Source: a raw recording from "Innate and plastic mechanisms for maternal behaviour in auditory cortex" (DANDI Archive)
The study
Virgin female mice can learn to retrieve isolated, calling pups while co-housed with a mother and litter. The authors imaged calcium in excitatory or inhibitory neurons of the auditory cortex of female mice while playing pure tones, recorded pup calls, and calls morphed faster or slower, to ask how much of the cortex's call sensitivity is innate and how experience and oxytocin shape it.

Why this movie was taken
It is one of many recordings, not chosen for what it shows and possibly uneventful. It shows the left auditory cortex, in vivo, of a pup-experienced (co-housed) C57BL/6 virgin female. Two-photon imaging of a calcium indicator (name not recorded) in inhibitory neurons; a cell brightens as calcium rises with firing. Pure tones were played, but their times and frequencies are not given. One grey panel, 230 frames about 0.26 s apart (0 to 58.62 s), from raw frames 372-605 of 1450. Each frame is a centred running mean of 5 frames (1.3 s) with slight smoothing, so fast events are blurred in time. Fine flickering grain is photon noise. Contrast is fixed; motion and bleaching are uncorrected; scale is not recorded; orientation may be rotated or mirrored.

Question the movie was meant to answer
Do inhibitory neurons in the auditory cortex of an experienced female change in brightness while pure tones are played, and if so which cells and when?

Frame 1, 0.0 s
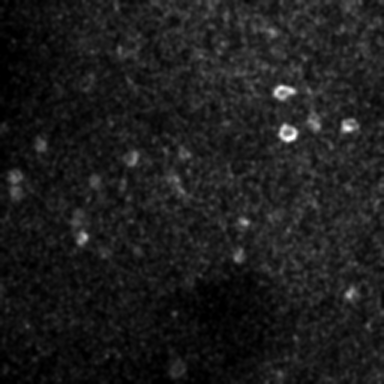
Inhibitory interneurons lie scattered through the left auditory cortex of this pup-experienced virgin, about fifteen to twenty visible cell bodies among excitatory neurons that carry no label. In auditory cortex generally, tones reach these GABA-releasing cells through thalamic and local excitatory inputs, and their output limits how strongly, how long and to which frequencies their neighbours fire. When an interneuron spikes, calcium enters through voltage-gated channels and the indicator brightens, fading over a second or so as calcium is pumped out. The recording asks which of these cells tones recruit; with tone times unknown, any rise can be called activity but not assigned to a sound.

At this moment two neighbouring somata are brightest, each a ring of cytoplasm around a dark nucleus, which suggests that the indicator is still kept out of the nucleus. One tapers to a point, probably the base of a dendrite. A third cell nearby is bright on one side, a dim one sits between them, and most others barely exceed the surrounding neuropil. A single frame cannot separate ongoing firing from high indicator expression or good focus, so these levels are only a starting baseline. The dark patch among the cells is probably the shadow of a blood vessel.

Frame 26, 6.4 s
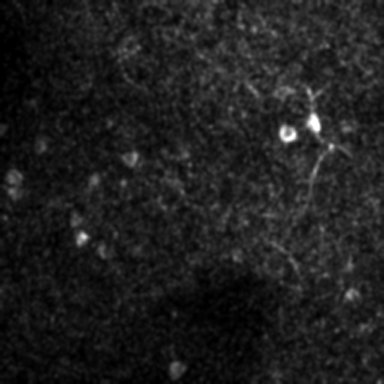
The dim interneuron in the bright cluster has begun firing strongly while two of its neighbours quiet down. Its soma brightens from about 2 to 4.4 s and stays high, and by 4 to 5 s it is about three times as bright as in the opening second, although the surrounding neuropil shows the cortex near its opening depth. Its dendrites light up by 3.1 s, one forking on one side and another bending and branching on the other. The longer branch fades by 5.4 s and returns at 6.4 s, just as separate neurites elsewhere come into view, so that flicker probably reflects the cortex moving in depth rather than a second bout of dendritic calcium entry. Dendrites leaving opposite ends suggest a bipolar or bitufted type, as in many VIP or somatostatin cells, but no marker confirms this.

The tapered cell and the half-bright cell fade over several seconds to less than half their opening brightness, so part of that brightness was probably activity. This is slower than one brief transient, so firing probably tapered off. The round neighbour stays bright, which argues against a focus shift as the sole cause. Inhibition by the active cell is possible, but the fading starts before its main rise.

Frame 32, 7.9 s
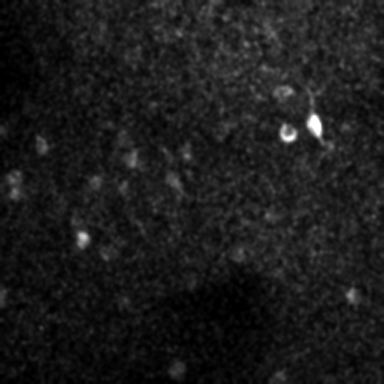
The bright interneuron probably still holds high calcium in its soma, while its dendrites disappear from view largely because the brain has shifted slightly in depth. The long branch stays visible until about 7.4 s, dims sharply at 7.7 s and is nearly gone by 7.9 s, yet the soma looks broader and remains at the top of the contrast range, where changes in firing are hidden.

Calcium can clear faster from thin dendrites than from a soma because they have more membrane per volume. That alone does not explain why separate neurites elsewhere also vanish, why the round neighbour's ring opens on one side, or why faint somata across the cortex become clearer. Those somata cannot be counted as newly recruited by a tone.

The branch's comings and goings therefore track movement through focus and cannot be counted as separate bouts of dendritic calcium entry. The sustained brightness of the soma is a different matter: movement changes how much of it is sliced, but it has stayed well above its opening level as the cortex shifted back and forth.

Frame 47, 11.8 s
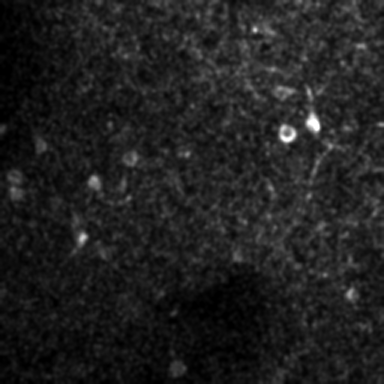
The bright interneuron still holds high calcium, but its slow flicker mostly reflects the cortex moving in depth. Its soma shrinks at 8.7 s, fills out by 9.7 to 10.5 s and shrinks again by 11.3 s. The round neighbour's ring closes when that soma is small and opens at 9.7 s when it is large, as expected if the focal plane slices both cells at changing levels. By 11.8 s the long branch shows beyond its bend while its base is missing, so this dendrite probably slopes through the tissue.

Calcium may still contribute: at 9.7 s both cells look much as they did at 7.9 s, yet the branch is clearly brighter, though the planes may not match exactly.

A small interneuron across the field is a better candidate for new activity. It brightens at 11.3 to 11.8 s and is brighter than at 8.7 s, when the bright pair looked similarly sliced. This is probably modest firing, with no known tone to link it to.

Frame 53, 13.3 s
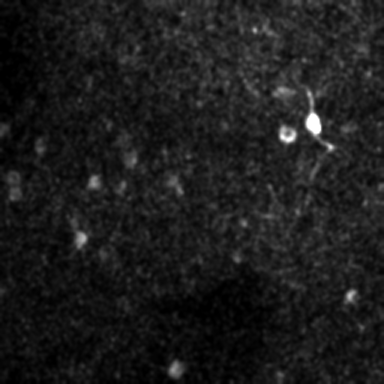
The bright interneuron still holds high calcium, and its dendrites can now be followed into opposite ends of the soma, strengthening the bipolar or bitufted reading without fixing its subtype. Much of this still reflects depth movement: the outer part of the long branch is clearest at about 12.3 to 12.8 s, then fades by 13.3 s while its base stays bright. The imaging plane probably slides along a sloping dendrite toward the soma, which looks fuller as the round neighbour's ring thins on one side.

The small interneuron across the field is the best new candidate for firing. It keeps rising to a peak near 12.5 s, about three times its brightness at 10 s, and has begun to fade by 13.3 s. When a similar set of neurites was in view near 7 s it stayed dim, so refocusing alone is a poor explanation. No tone can be assigned.

An interneuron beyond the vessel shadow brightens from 11.8 to 12.3 s and stays raised until about 13.1 s. It was only modestly raised near 7 s, so it may have fired too, though depth probably contributes.

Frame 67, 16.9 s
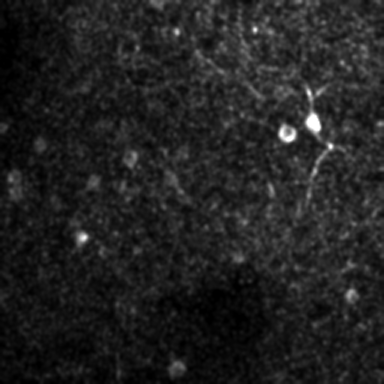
The bright interneuron keeps high calcium in its soma, while the coming and going of its dendrites follows depth movement. Dendrites at both ends dim from 13.3 to 14.6 s and stay weak until 15.6 s. The long branch starts to return at 16.4 s, and by 16.9 s the other end shows its fork and the bend proves to be a branch point with a side twig. Separate neurites across the cortex appear at the same time, and the branch is about as bright as at 7 and 12.5 s, when the same neurites were in view. One sustained calcium elevation seen repeatedly at that depth explains this without a fresh burst.

Near 16 s the surrounding tissue looks close to its depth in the opening second, which gives a useful comparison. The bright soma is about four times as bright as it was then, while the half-bright and tapered cells are well under half as bright. Depth alone is a poor account of such opposite changes, so firing in this cell has probably been sustained for over ten seconds while its two neighbours became quieter. Inhibition or opposite shared drive could link them; nothing here shows which.

The interneuron beyond the vessel shadow dims after 13.3 s and does not recover its earlier brightness, compatible with a brief bout of firing ending, though refocusing could do the same.

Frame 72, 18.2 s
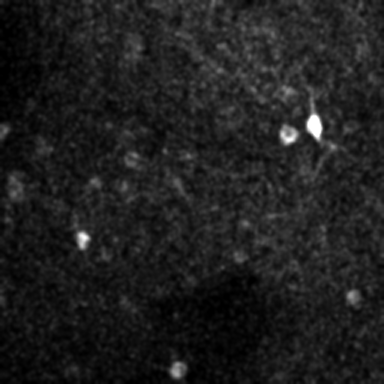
The bright interneuron still holds high calcium in its soma, and its dendrites fade mainly because the cortex slides in depth again. The soma fills out by 17.2 s; the long branch then loses its outer part by 17.9 s, leaving only a faint branch point and stub at 18.2 s. This matches the sloping dendrite inferred earlier. Separate neurites vanish too, faint somata return beside the pair, and the round neighbour's ring opens and dims, so that dimming cannot be read as less firing.

The brightest interneuron on the far side of the field probably fires as well. It climbs from 17.2 s to about one and a half times its brightness at 16.9 s by 17.9 s and is still high at 18.2 s, well above its level in any earlier slice. Movement could add to this, since it also rose slightly during earlier shifts.

The interneuron beyond the vessel shadow brightens by 17.4 s and stays raised. Around 13.3 s it dimmed during a seemingly similar shift, so modest firing is plausible, though its changed outline leaves refocusing open.

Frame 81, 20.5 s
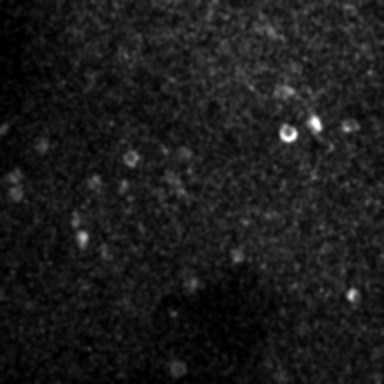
The bright interneuron is now losing calcium while the cortex moves toward the depth imaged at the start. Its soma shrinks quickly by 18.4 s, then more slowly to a narrow bright core with dimmer edges at 20.5 s, and its dendrites break into pieces detached from the soma. Part of this is a new slice through the cell, because a wedge-shaped neighbour and one that is brighter on one side emerge, probably the tapered and half-bright cells of the first frame.

The return to that depth tests the early reading. The soma is still more than twice as bright as in the opening second, and the two re-emerging neighbours are only about half as bright as they were then. Refocusing alone should have restored the first picture, so the bright cell probably did raise its calcium and the neighbours lost some; both changes are now reversing.

The round neighbour's ring brightens while staying open on one side, whereas earlier a small bright soma went with a closed ring. A tilted shift could explain this as well as a calcium rise.

The interneuron beyond the vessel shadow fades to a faint ring by about 19.5 s, so its firing remains unproven.

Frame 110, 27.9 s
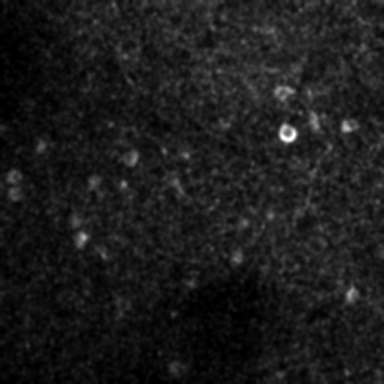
The bright interneuron's calcium has fallen most of the way back, and depth movement then carries its soma in and out of the imaging plane. The soma shrinks to a grey wedge by 23 to 24 s, at less than half its brightness near 15 s although the surrounding tissue looks alike, so firing has probably slowed or stopped. It rebounds at 26.6 s with dendrites rejoining both ends, then fades to a faint streak at 27.9 s. During the rebound the round neighbour's ring opens and dims and the half-bright cell weakens; all reverse together within about a second, as expected if the cortex shifts briefly in depth. Even then the soma is dimmer than in a similar slice near 10 s. Outer parts of the long branch remain visible while the soma is nearly gone, supporting a sloping dendrite.

The half-bright cell has recovered as the bipolar-looking cell faded, reversing their opening exchange.

An interneuron near the middle of the field brightens from 21.8 s, and at 24.1 s shows a bright soma with a long, beaded dendrite, then fades by 25.3 s. The cluster changes little from 23.0 to 24.1 s, so a calcium burst may have contributed, but a small depth shift could also reveal that dendrite.

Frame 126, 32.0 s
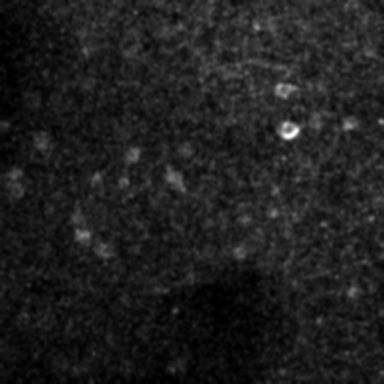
The half-bright interneuron is the best candidate for firing here: it nearly doubles in brightness from 27.9 to 29.2 s, while the round and tapered neighbours' rings hold their shape and part of the long branch stays visible. The mid-field interneuron, probably the one with the beaded dendrite at 24.1 s, rises over the same second or so from a faint streak to a bright soma with short processes. It only slightly exceeds its level at 24.1 s, and a faint soma and small rings also appear, so the two may share an excitatory input or a local depth shift may reveal the mid-field cell.

From 29.9 s movement dominates. The formerly bright interneuron regains a plump soma and a process as its long branch vanishes, then fades to a smear by 32.0 s without that branch returning. The imaging plane has probably passed through this cell from the branch side, so its dimming need not mean silence. The half-bright cell and the mid-field cell also weaken, but calcium clearance cannot be separated from the shift. The round neighbour's ring stays bright, now strongest on one side.

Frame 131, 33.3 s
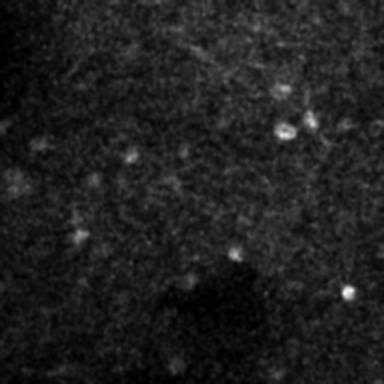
The formerly bright interneuron comes back into the imaging plane, which supports the view that its fade at 32.0 s was mostly loss of focus. Its soma grows from a smear at 32.3 s to a bright wedge by 33.3 s, with pieces of dendrite off both ends. Meanwhile the round neighbour's ring flattens and dims, the half-bright cell thins to a faint ring, the mid-field cell fades and separate neurites appear elsewhere. Such changes across many cells mark a depth shift, so the fading cells need not have fallen silent.

A compact interneuron beside the vessel shadow, far from the cluster, is the better candidate for firing: it is dim until 32.5 s, then brightens steeply to rival the cluster by 33.3 s. A cell at the shadow's edge rises more weakly over the same second. Shared excitatory drive could recruit both, but the same shift could bring both into focus. A brighter soma without further movement, or a decay over a second or so, would favour calcium.

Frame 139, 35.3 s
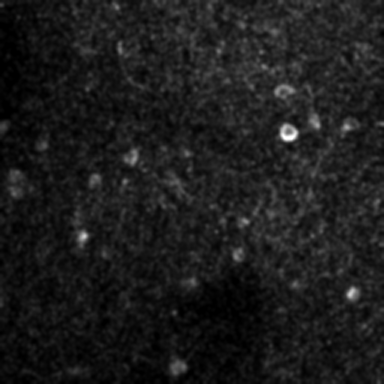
The compact interneuron beside the vessel shadow probably fired: after peaking near 34.0 s it is about three quarters as bright by 34.6 s and half as bright by 35.3 s. Most of its fall follows the main jolt, while the tissue settles, and at 35.3 s, at a depth much like the early one, it is still brighter than at the start. A steady decay over a second or two suits calcium clearance, although the shift may have exaggerated its rise.

Most other interneurons change because a different slice of each is imaged as the cortex returns. From 34.0 to 34.3 s the formerly bright interneuron dims. By 34.6 s an outer stretch of dendrite, probably its long branch, shows beyond the faint soma, and by 35.1 s the tapered and half-bright cells emerge again. The round neighbour's flattened ring becomes round and bright by 34.6 s, but this only restores its usual brightness, so settling tissue explains it without added firing.

The cell at the shadow's edge dims earlier and turns hollow, as its nucleus probably enters the plane. That leaves my suggestion of shared drive possible but unproven.

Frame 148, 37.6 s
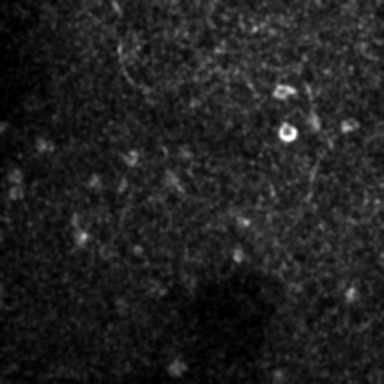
The cluster stays close to one depth until about 36.3 s, giving a rare steady view, and the round neighbour keeps its bright ring throughout. This cell may be firing steadily, express much indicator or simply be well placed in focus; its saturated rim cannot tell us which.

From 36.9 to 37.4 s the tapered interneuron brightens clearly and stays bright, while dendrites at both ends of the formerly bright bipolar-looking cell sharpen. Shared excitatory input could raise calcium in both. However, the tapered cell becomes more angular, the half-bright cell opens around a probable nucleus, and the round cell gains a small bump, perhaps a dendrite base. A small depth shift therefore contributes, and the reappearing dendrites mark a depth close to those near 7, 12.5 and 17 s. The tapered cell is about twice as bright now as it was then, so it is the better candidate for firing, while the bipolar-looking cell is far dimmer than then, as expected if its earlier calcium has cleared. No tone can be assigned.

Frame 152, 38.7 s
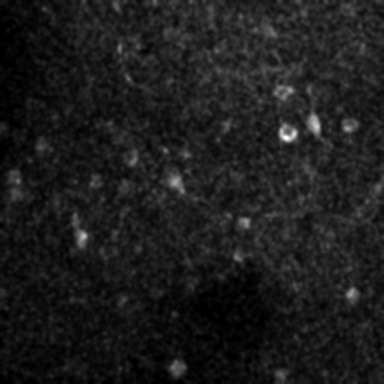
The cortex is sliding in depth again, moving the imaging plane from the bipolar-looking interneuron's long branch back into its cell body. Little changes until about 37.9 s; the long branch then weakens, and between 38.1 and 38.7 s the soma fills out into a bright spindle with a process at one end and a faint continuation at the other. That shape strengthens the bipolar reading, and the exchange of branch for soma again fits a sloping dendrite.

The tapered interneuron dims to a faint ring over the same second. Calcium clearance after the firing suggested near 37 s could contribute, but the round and half-bright neighbours dim too, so the shift probably accounts for much of it.

The mid-field interneuron brightens sharply by 38.7 s, just as the bipolar cell's soma returns. A similar pairing occurred around 29 to 30 s, which weakens my reading of that earlier rise as firing: this plane may simply favour both cells, though shared activity remains possible.

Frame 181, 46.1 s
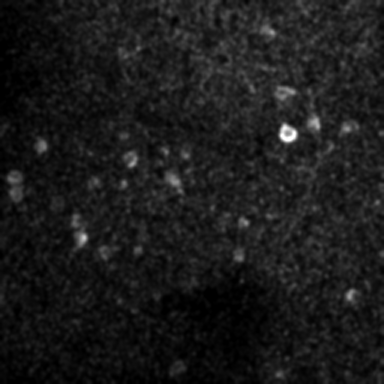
An interneuron beyond the cluster, on the side away from the vessel shadow, shows a clear sign of firing. It is faint through 41.2 s, very bright by 42.5 s, peaks near 42.8 s at about three times its earlier level, and has faded to near that level by 44.3 s. This fast rise and decay over a second or two suits a burst of spikes followed by calcium clearance. The bipolar-looking soma and round neighbour look much alike at 38.7 and 43.5 s, yet this cell is bright only at the later time, so a depth shift is a poor explanation. A tone may have driven it, but spontaneous firing is equally possible.

It brightens a second time, to about half that peak, from 44.8 to 45.8 s. The mid-field cell and a compact cell between it and the vessel shadow step up at the same moment, and all three drop together at 46.1 s. A step as long as the frame averaging points to a jolt lasting only a fraction of a second. Calcium cannot clear that fast, so refocusing is the likelier cause than shared firing.

Movement still dominates in the cluster: the bipolar cell's soma shrinks, refills and shrinks again, while the round neighbour's ring is most complete when that soma is small.

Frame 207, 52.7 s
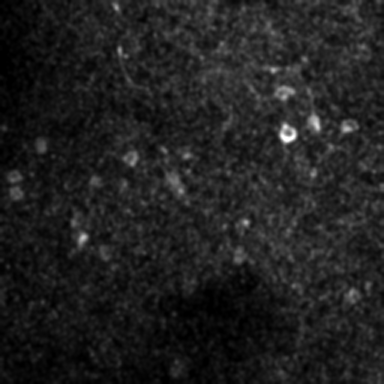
No interneuron repeats the strong, isolated burst seen near 42.5 s; most changes here come from the cortex shifting in depth and returning. The cluster changes little until 48.4 s. At 49.4 s the bipolar-looking cell fills out while the round neighbour's ring opens and the tapered cell fades. Its long dendrite then comes into view from the base outward: a stub at 49.4 s, the fork and part of a branch at 50.4 s, and a beaded outer stretch at 51.7 s. This is the clearest support yet for a sloping dendrite, and is far too slow to be a spreading spike.

The mid-field interneuron also brightens at 49.4 s and fades by 50.4 s, again alongside the bipolar soma, so its earlier rise near 29 s was probably refocusing too.

From 51.7 to 52.7 s the bipolar, tapered and half-bright cells brighten together while the round ring changes little. Shared input could add some calcium, but the tapered cell's altered outline keeps a small depth shift likely.

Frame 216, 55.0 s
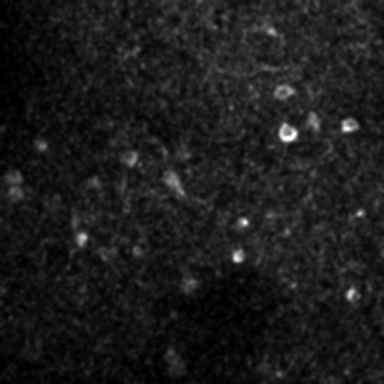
Two compact interneurons near the vessel shadow probably fire together, the best sign so far of shared drive. The one at the shadow's edge, apparently the cell that brightened at 33.3 s, and its smaller neighbour are dim at 52.7 to 53.2 s, climb from about 53.5 s, are brightest around 54.3 to 54.8 s and begin to dim by 55.0 s. At its peak the shadow-edge cell is about four times as bright as at 53.2 s and the smaller one more than twice. Much of the rise is already present at 53.8 s, while the round and bipolar-looking cells still look much as they did at 53.5 s. The tissue around them resembles its opening state, when both cells were clearly dimmer, so refocusing is a poor explanation for most of the rise.

The compact interneuron that flared near 34 s joins them more weakly, rising to less than twice its level and peaking at about the same time. Both it and the shadow-edge cell also rose near 33 to 34 s, so a common excitatory input, perhaps a tone, could recruit them. No stimulus time confirms it.

A depth shift overlaps later: by 54.3 s the tapered cell has closed into a ring, the half-bright cell has begun to brighten and the round ring has thinned on one side; the bipolar soma then fades. A small spot, perhaps a dendrite, also brightens and could be either.

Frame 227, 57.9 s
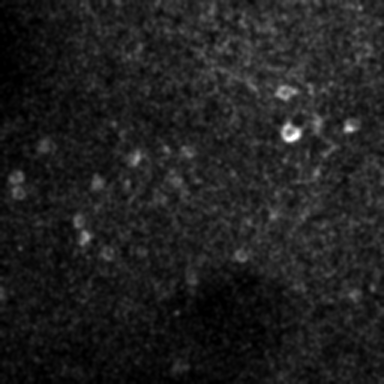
The compact interneurons near the vessel shadow probably stop firing together. The pair loses much of its brightness by 55.5 s and is close to its earlier dim level by 56.1 to 56.3 s, while the round neighbour's ring barely changes; the weaker third cell, the one that flared near 34 s, falls over the same second. A decay over about a second suits calcium clearance after a shared burst. It is not decisive alone: the bipolar-looking soma fills out over the same second, and the half-bright cell's dark centre closes, so the cortex also shifts a little. The shadow-edge cell goes from a solid spot to a faint ring, as it did near 35 s, which slicing through its nucleus could also produce, but its rise began while the cluster held still.

From 56.8 s depth movement dominates. The bipolar soma thins as its bent long branch returns by 57.9 s, and faint somata across the field resolve into rings, so those cells are probably refocused, not recruited.

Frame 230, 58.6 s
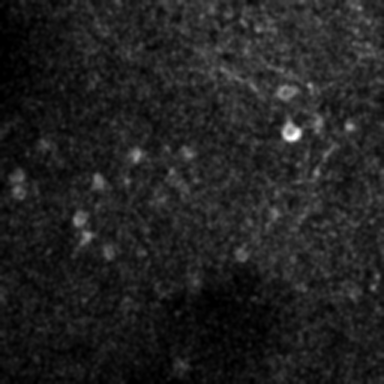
The imaging plane probably keeps sliding outward along the bipolar-looking interneuron's sloping dendrite, and no cell shows a convincing burst of firing. The stretch joining its dim soma to the bend fades by 58.4 to 58.6 s, while the stretch beyond the bend lengthens toward a bright swelling that may belong to the same branch.

The other cells fit this shift. The half-bright cell shrinks to a small spot, as if only its edge is still in the plane, and the tapered cell dims to a smoother ring while long neurites near it sharpen. The round neighbour stays bright and grows a pointed extension, probably a dendrite base entering the plane. Lower calcium could add to the dimming, but its match with the outline changes favours refocusing.

Over the whole recording, the bipolar-looking cell's rise between about 4 and 20 s is the longest sign of activity, and the brief bursts near 12.5, 34, 42.8 and 54.5 s in smaller cells are the others that depth explains least well. Without tone times, none can be called a sound response.

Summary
Inhibitory interneurons in auditory cortex release GABA and limit how strongly, how long and to which frequencies nearby neurons fire. When they spike, calcium enters and the indicator brightens. Here the cortex shifted repeatedly in depth, so many brief changes reflect which slice of each cell was imaged, but several cells also changed when the tissue around them had returned to a similar depth. One bipolar-looking interneuron did so most: dim at 0 s, its soma was about three to four times as bright from roughly 4 to 18 s, fell between 18 and 23 s and never regained that level. Its sloping dendrites came and went with depth on top of this. Two neighbours, the half-bright and tapered cells, faded as it rose, and the half-bright one recovered as it fell. The round neighbour kept a bright ring nearly throughout, from high calcium, strong expression or good focus. Shorter bursts probably occurred in a small cell across the field near 12.5 s, a compact cell beside the vessel shadow near 34 s, a cell away from the cluster near 42.8 s, and a pair near the shadow at 54.5 s.

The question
The movie answers this partly: interneurons do change in brightness, and some changes are credited to firing, but none to a tone. The strongest long change is the bipolar-looking soma: with the surrounding tissue at a similar depth, it was about four times brighter near 16 s than in the opening second, and less than half as bright at 24 s as at 15 s. The strongest short changes are the isolated cell, faint at 41.2 s, brightest at 42.8 s and near its starting level by 44.3 s, and the shadow-edge cell and its small neighbour, rising from 53.5 s and dim again by 56.3 s. The compact cell's flare at 34 s overlapped a sideways jolt but decayed as the tissue settled. Brief steps such as those at 26.6 s and 45 s are mainly refocusing. Tone times, frequencies and depth-corrected traces are needed; lack of evident firing elsewhere does not show that cells ignored the tones.

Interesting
1. The shadow-edge cell, its small neighbour and, more weakly, the compact cell rose together near 54.5 s. The shadow-edge and compact cells also rose together near 34 s, and again in another recording of this field during pup calls. Common excitatory input or electrical coupling, which is known to promote synchronous firing in some cortical interneurons (PMC4987578), could explain this. Confidence is moderate that they covary, low on the cause. Repeated imaging with tone times and paired recordings would test it.

2. The bipolar-looking cell was brightest when its half-bright and tapered neighbours were dimmest, even among moments of similar depth. VIP interneurons, often bipolar, mostly contact somatostatin interneurons (PMC6751373), so direct inhibition is possible; opposite shared input or leftover depth differences could also do it. This is a guess. Staining for VIP and somatostatin and stimulating the cell would test it.

3. The bipolar-looking cell appears solid at 16.9 s, without the dark nucleus its round neighbour shows. Its indicator may have entered the nucleus, or saturation and slicing may hide the nucleus. I am confident in the shape, unsure of the cause; an unsaturated depth stack would separate these.

4. The depth shifts recur over seconds and may follow body movement, which is known to displace the brain by several microns in awake mice (PMC7318612) and to activate VIP cells in auditory cortex (PMC6751373). Some real activity could therefore accompany the shifts. Recording running, pupil and breathing with a calcium-insensitive reference label would test it.

